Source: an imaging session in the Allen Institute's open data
# A motor cortex neuron gains a fast answer to a tone, loses it, and gets it back

For thirteen minutes, one neuron in a mouse's motor cortex controlled the animal's water supply and did little about it. It fired a large burst about twice a minute, as it had at rest. Then it changed. Bursts came six times as often, and on most trials one began within a tenth of a second of the tone that opened the trial. None of the 31 other recorded cells gained such a response.

Ten minutes later the mouse stopped drinking, and the neuron fell back to its old habits within one trial. Two minutes after that, for the session's last three trials, its bursts and its tone response returned, although the mouse never drank again. In this one session, what the cell had acquired behaved like a mode of activity that could be switched on and off.

## The circuit and the task

The cells lay 150 µm deep in primary motor cortex, in the upper part of layer 2/3. Excitatory neurons in this layer combine input from the thalamus, from other cortical areas and from one another, and pass the result to the deeper neurons that project out of cortex. A brain–computer interface asks this network an unusual question: can it find the one cell, among thousands, whose activity now earns reward?

The animal was a head-fixed, water-restricted female, about five and a half months old. A two-photon microscope followed 32 hand-picked cells at 58 frames a second. Their fluorescence rises with calcium, and so with firing, and includes some glow from surrounding axons and dendrites. The mouse carried a driver gene for excitatory neurons, but her records name neither the indicator nor the labelled cell type.

One cell, the conditioned neuron, drove a water spout. From the start of a 0.1-second tone, the spout advanced at a speed set by that cell's brightness. If it covered 7 mm within ten seconds, a lick released water. After a reward the spout stayed for three seconds, then withdrew once the cell had been quiet for 0.2 seconds. The next tone followed about 0.75 seconds later. The session held 142 trials in 26 minutes, with 131 arrivals and 122 rewards. The experimenter lowered the gain, the spout speed per unit of brightness, four times, ending at 37% of its first value. The mouse licked in anticipation from the first trial, so she probably knew the apparatus.

Below, responses are percentages of a cell's baseline brightness. A burst is a calcium transient reaching at least 60% above baseline, which probably reflects several spikes. "Early" means trials 1–45 and "late" means trials 87–131, two blocks chosen after seeing the data.

## The conditioned neuron alone gained a tone response

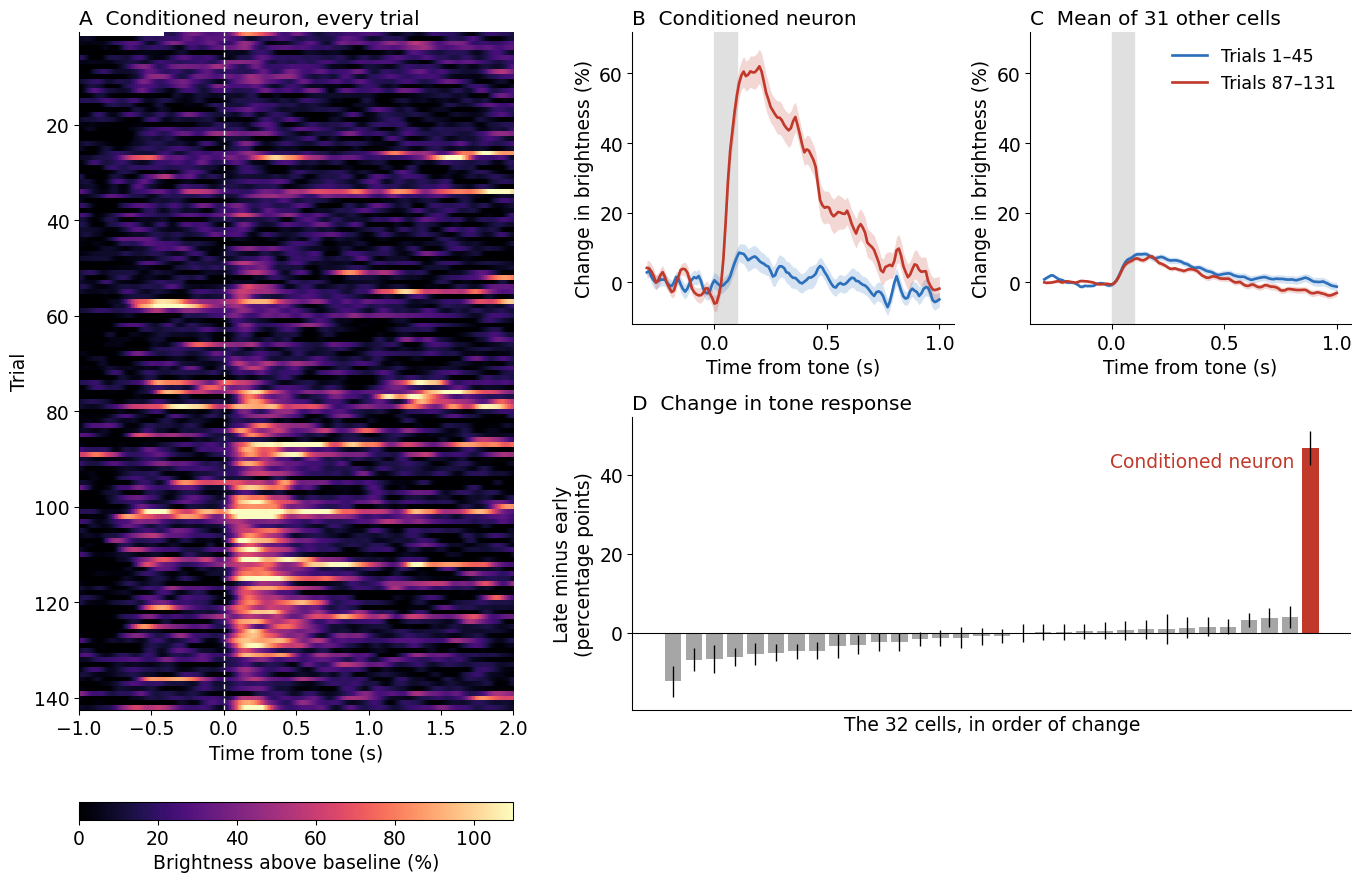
The conditioned neuron began as an unremarkable listener. Early in the session it brightened by 5% in the third of a second after the tone, which ranked it twentieth of the 32 cells. Late in the session it brightened by 52%. A burst peaked within 0.4 seconds of the tone on 3 of 45 early trials and on 31 of 45 late trials. Equally long windows elsewhere in the late trials held a burst only 7% of the time.

The other cells averaged 7% early and 5% late (panel C). The largest increase among them was 4 percentage points, against 47 for the conditioned neuron (panel D). None of 10,000 shuffles of the trial order gave any cell so large a change. Simply halving the session gives the same picture, 8% against 41%. A general rise in arousal, or in background glow, should have raised the other cells' responses too.

The new response was fast. It reached half its height about 60 ms after the tone, give or take a few tens of milliseconds, peaked near 0.2 seconds and had halved again by 0.45 seconds. Its onset followed the tone and ignored small variations in the timing of the preceding withdrawal. At 100 ms the spout had moved only about 0.05 mm, and the first lick typically came five seconds later. Neither the spout's approach nor licking can have started it. The spout's motor, however, started within about 30 ms of the tone, so its noise may be part of the cue, and a quick twitch could have accompanied the response.

The tone already reached this patch of cortex. It brightened 24 of the 31 other cells and dimmed none, and their average reached half height at about 50 ms. Much of this small, shared rise could be background glow rather than each cell's own firing. In other work, an auditory go cue travels from the midbrain through the thalamus and reaches a more frontal part of motor cortex in about 25 ms (Inagaki and colleagues, Cell, 2022). The likeliest reading is that the conditioned neuron came to burst in answer to a fast input that was present all along. This recording does not identify the pathway.

The timing is unusual for this task. Across 78 sessions, Daie and colleagues (bioRxiv preprint, 2026) found that conditioned neurons increased their activity mainly in the last second before reward, with minimal change early in the trial. Here the cell's push on the spout did roughly double in the last second, but it grew 2.6-fold in the first. That study examined the first 40 trials of each session, and over that span this neuron had hardly changed.

## Bursting took hold only after the task became hard

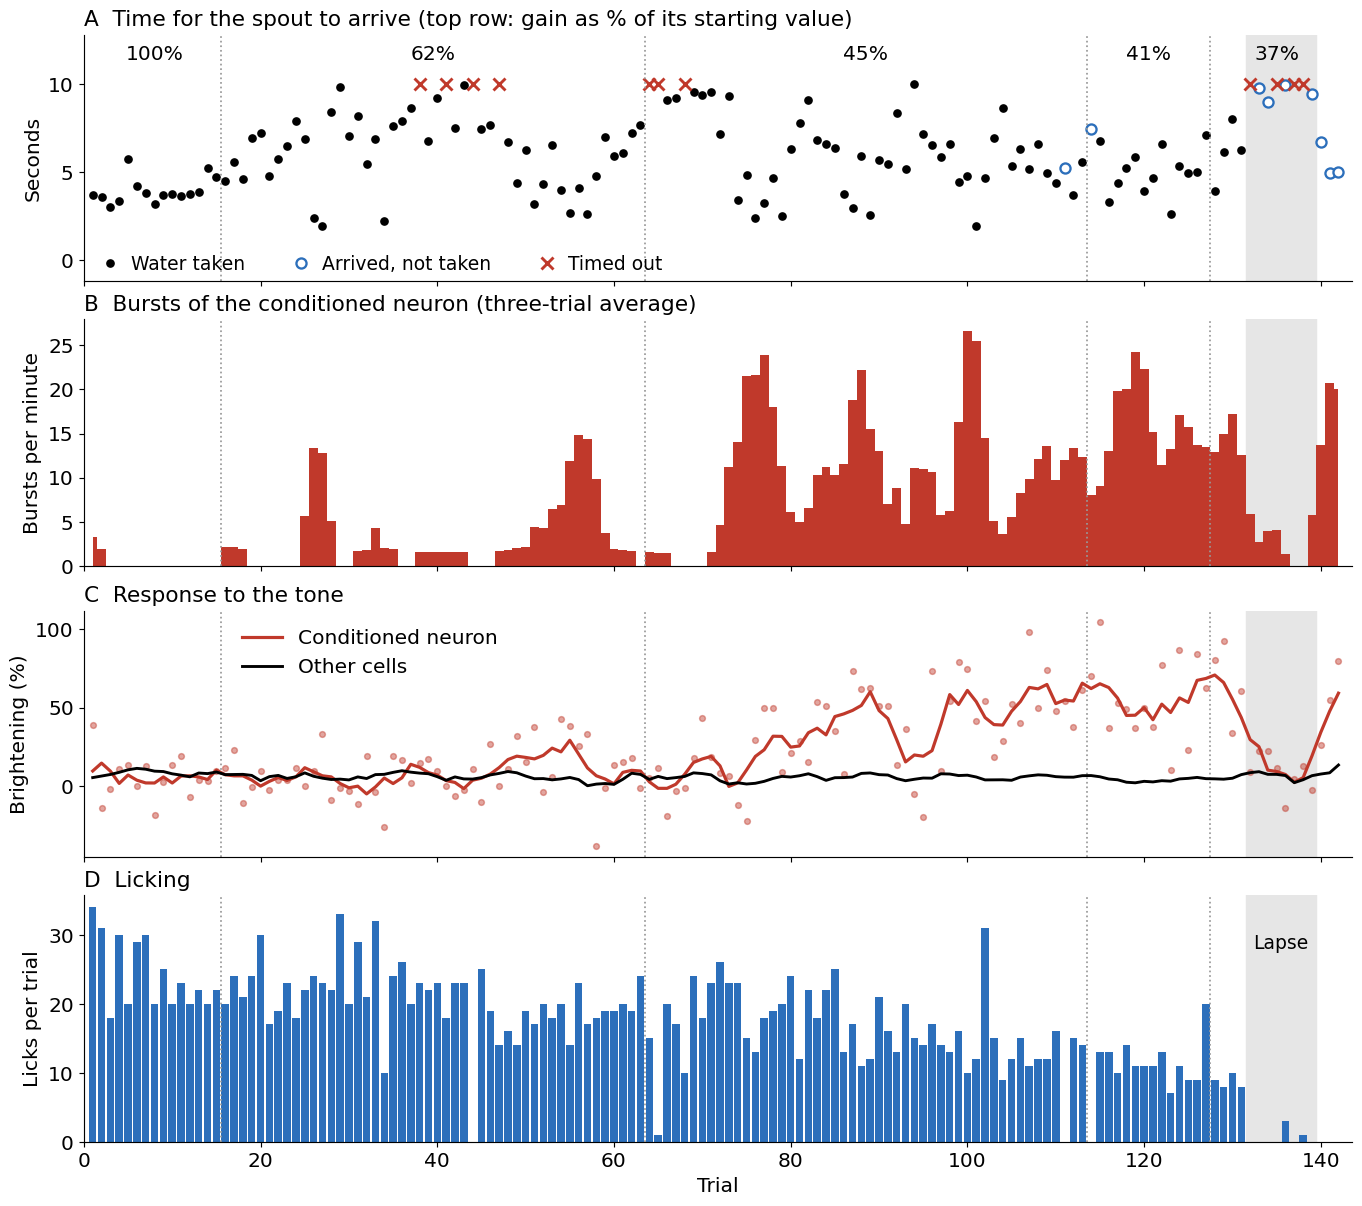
The conditioned neuron produced 2.3 bursts a minute during a short rest before the task (four bursts in all), and 2.2 a minute over the first 73 trials. From trial 74 to trial 131 it produced 13 a minute (panel B). It had made false starts, bursting briefly around trial 26 and again around trial 55, and each time it went quiet again.

Until then the task had asked little of it. The brightness at which the spout began to move lay below the cell's resting level, so the spout crept forward even without bursts. Of the first 66 rewards, 48 came with no burst at all. The cell's resting signal alone predicts arrival times of 4.3, 6.9 and 9.5 seconds at the first three gains. The observed medians were 3.8 seconds for trials 1–15, 7.1 for trials 16–45 and 9.5 for trials 64–73. Early success was therefore no evidence of learning.

The second cut in gain pushed this free ride to the ten-second limit, and three of the next five trials timed out. The lasting change came about two minutes after that cut. From then until trial 131 the spout arrived on all 58 trials, in a median of 5.3 seconds, despite two further cuts (panel A). The resting signal would have needed 9.5 to 11.5 seconds.

A plausible mechanism is that bursts became worth reinforcing only once they separated water from no water. The false start around trial 55 also followed four timeouts in ten trials, but the one around trial 26 followed none. These few sequences cannot establish a cause, and there was no control period with the spout disconnected.

## The cell became readier to burst at all times

The new activity was not confined to the moments when it paid. After the switch, and leaving the tone response aside, the neuron burst 10.3 times a minute while it controlled the spout. Between trials, when bursts moved nothing and could even delay the next trial, it burst 9.3 times a minute. From the early block to the late block, bursts unrelated to the tone rose about ninefold, much like the tenfold rise in bursts at the tone.

One change could explain both. If the cell sat closer to its firing threshold, through more steady excitation or less inhibition, many existing inputs would trigger bursts more often. The tone would stand out because it arrives at a fixed moment. No synapse carrying the tone would need to change.

Two observations suggest that this is not the whole story. The tone response matured later than the bursting. In trials 74–86, background bursts were already at their late rate, yet the tone response was only 24%, about half its eventual size. The gap narrowed but remained on trials where the cell was quiet just before the tone (35% against 57%). Also, the cell's response to the spout's withdrawal, at first larger than its tone response, grew only from 11% to 18%. A rise in readiness may have come first and a preference for the tone afterwards, though that order rests on 13 trials, and the tone response had already crept up to 13% in trials 46–73.

The rise in bursting was sparse but not unique. One other cell, with no control over the spout, went from 0.6 to 4.7 bursts a minute over the same period, without any gain in its tone response. No remaining cell added much more than one burst a minute. The conditioned neuron also stayed tied to its surroundings. In held-out stretches of the late trials, the other cells predicted 35% of its fluctuations, a typical figure for this field, although shared background glow contributes to it.

## The new mode switched off and on within a trial

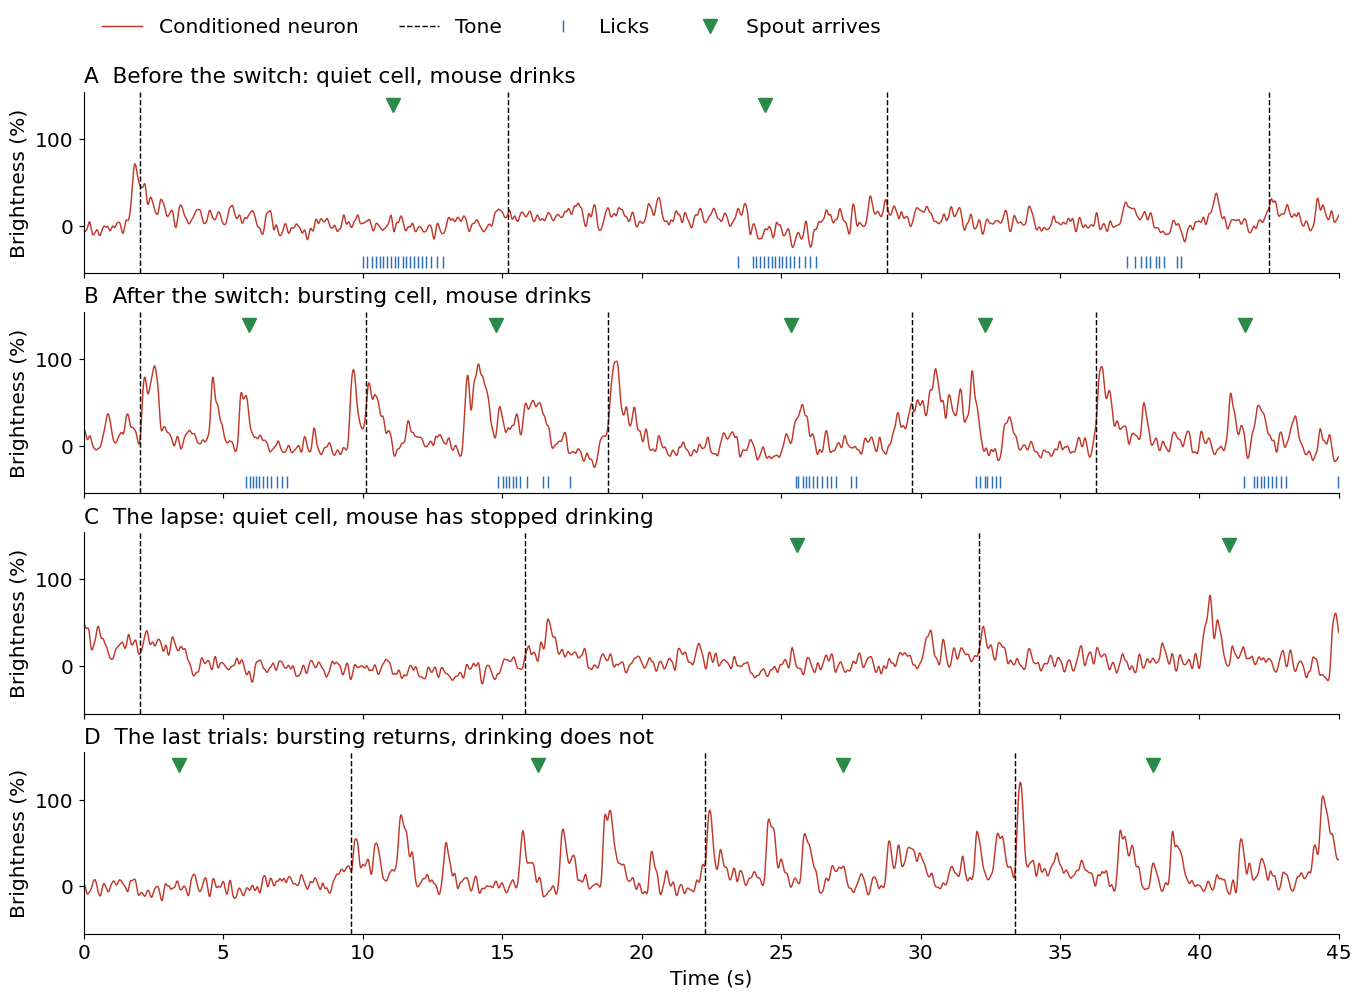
Licking waned through the session, from 23 licks per trial early to 13 late, as expected of an animal becoming sated. After trial 131 the mouse took no more water, and she licked only four times in the remaining eleven trials.

The conditioned neuron went quiet on the first of those trials, straight after a reward (panel C). For eight trials, about two minutes, it burst 1.5 times a minute and its tone response averaged 8%. No run of eight late trials had averaged below 26%. Half of the eight trials timed out. The tone was still reaching the cortex, because the other cells answered it as before (5.6%, against 5.4%). The neighbour that had taken up bursting also carried on, at 5.1 bursts a minute.

On the last three trials the conditioned neuron resumed (panel D). It produced 12 bursts, about 21 a minute, and its tone response averaged 54%, with a burst at two of the three tones. The spout arrived in five to seven seconds each time, and the mouse did not lick once.

The surrounding cells did not simply return to their earlier state. Their tone responses rose to 14%, the bursting neighbour produced no bursts, and a third cell went from about 1 burst a minute to 14. The return came shortly after one of the session's two largest field-wide surges of activity, and the lapse had begun with a smaller one. The mouse may have shifted her body or changed her level of arousal at both moments.

Three trials are thin evidence, but two earlier trials point the same way. On both, the mouse let the spout arrive and ignored it, and the conditioned neuron still answered the tone with 54% and 70%. Its activity was therefore separable from drinking.

A change that vanishes in one trial and returns without further reward is unlikely to have been erased and relearned. More probably, its expression depends on an input that varies with the animal's state, such as attention, posture or a covert movement. Lasting synaptic change could still lie underneath. Daie and colleagues found that this kind of learning alters local connections, especially those of neurons active before the trial begins. One guess is that such neurons hold the conditioned cell near threshold, and that they fell silent during the lapse.

## Large bursts explain about half of the extra push

From the early block to the late block, the signal that drove the spout during trials rose by 86%. Bursts in the first second of the trial supplied a third of that increase, and later bursts a fifth. The remaining 46% came from a higher level between bursts, which alone would have delivered the spout in about seven to eight seconds. That share shrinks to about a third if smaller transients and the bursts' tails are counted as bursts.

Part of the higher level may not be neural. The tissue drifted about 9 µm sideways over the session, and the cell's baseline brightness rose by 12% in step with it (correlation 0.91, though 0.84 with elapsed time alone). Other cells' baselines changed by anything from −28% to +30%. Some of the drift even coincided with the switch at trial 74. But during the lapse, with the tissue still displaced, 85% of the extra drive disappeared, including about 60% of that between bursts. This suggests that small, unresolved firing supplied much of the higher level.

Drift is a poor explanation for the bursts themselves. The largest burst before the switch was as tall as the largest after it (133% and 132%), so the cell had been visible all along. Across the last rewarded trials, the lapse and the return, the tissue's average sideways position stayed within about 1 µm while the burst rate changed more than tenfold. The improvement in performance was probably mostly neural, with a smaller share of optical luck.

## The neighbours change as the spout arrives and withdraws

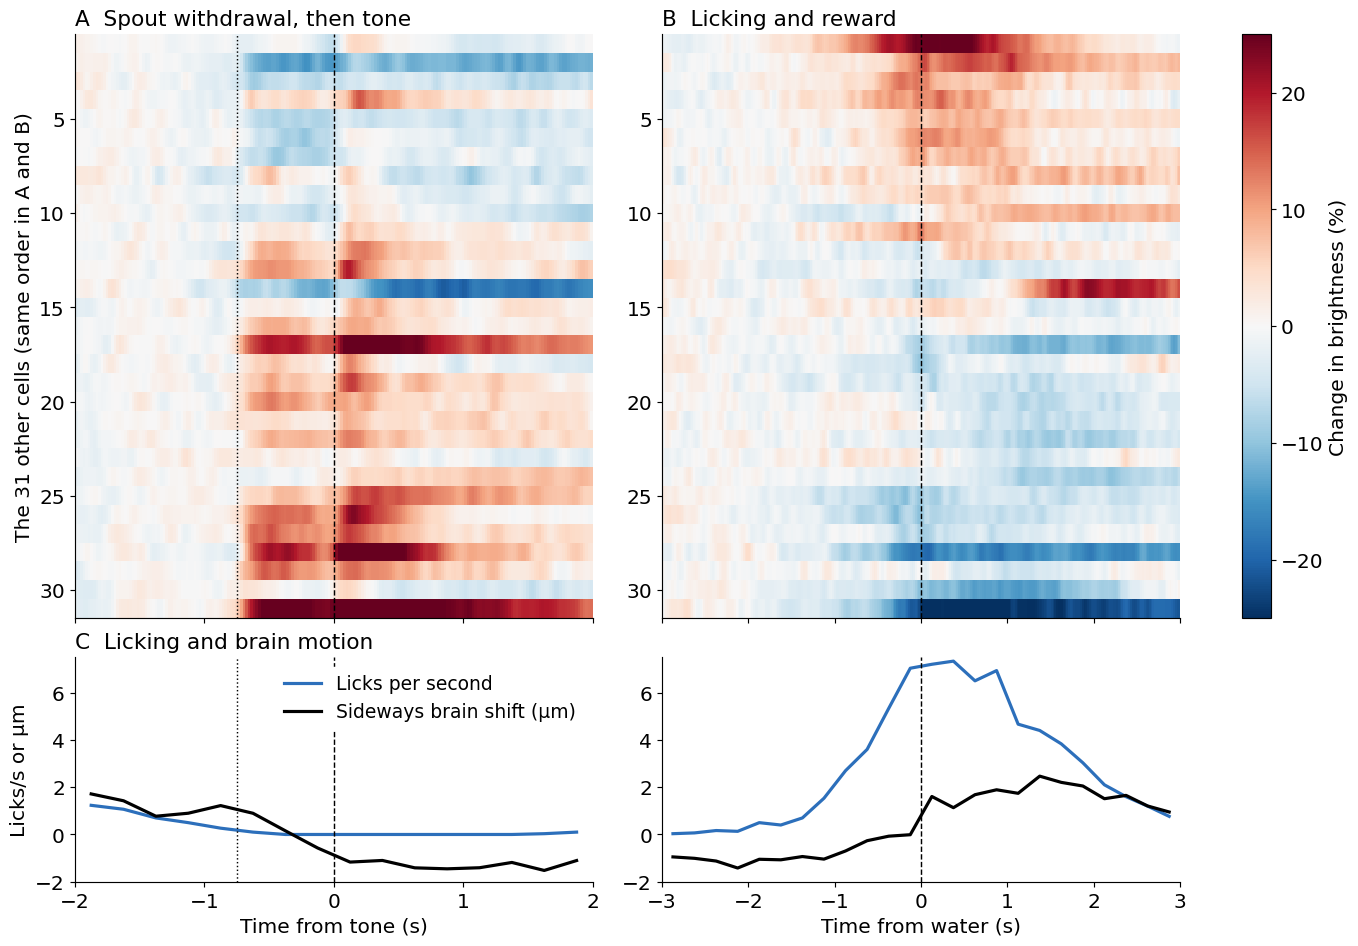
The spout's withdrawal (dotted line in panel A) brightened 16 of the 31 other cells and dimmed 6, and the tone then added a second, brief rise. During drinking, 10 cells brightened and 14 dimmed, by as much as 20% and 24% (panel B). These counts exceed what randomly shifted event times produce. The figure orders the cells using one half of the trials and shows the other half. Each cell's drinking response kept its place in the pattern from early to late (correlation 0.86).

Cells that dimmed during drinking tended to brighten at withdrawal, and the reverse (rank correlation −0.59, measured on separate trials). This is largely one pattern ending. Measured against mid-trial brightness, the drinking pattern was still present just before withdrawal (0.67) and only faintly reversed just after it (−0.19). The same step occurred at 13 withdrawals that followed no reward and no recent licks. The field seems to enter one state while the spout is near and leave it when the spout retreats, perhaps as the mouse adopts and releases a posture.

The conditioned neuron began among the cells that dimmed during drinking. Early on it fell by 16%, and it never burst in the two seconds that followed any of its first 66 rewards. After the switch it burst 12 times across 56 such periods, and by the late block the dimming had gone. Dimming weakened in other cells too, however, as licking became less vigorous.

This is the least secure finding. The brain moved about 3 µm sideways when the mouse drank, apparently in depth as well, and slid about 2 µm back at withdrawal (panel C). Motion could account for half to four-fifths of the drinking pattern and up to half of the withdrawal pattern, so a dimmed cell here is not necessarily an inhibited one. The tone response is less exposed to this doubt, since no licks accompanied it and no cell dimmed.

## What the session adds

In this mouse, the conditioned neuron went from resting-level activity to frequent bursting once its resting signal was barely enough to earn water. Its most reliable burst came at the tone, a signal that already reached the surrounding tissue and that no other recorded cell amplified over the same trials. The new activity could vanish and return within a trial.

The evidence is one conditioned cell among 32 chosen by hand. The mouse had no running wheel, and neither her body movements nor the cells' positions were available. Whether the neuron changed its own inputs, or the mouse found a movement or state that happens to recruit it, remains open. Either way, the cell's activity at a given moment was an incomplete guide to what had been acquired: during the lapse it looked untrained, and two minutes later it did not.

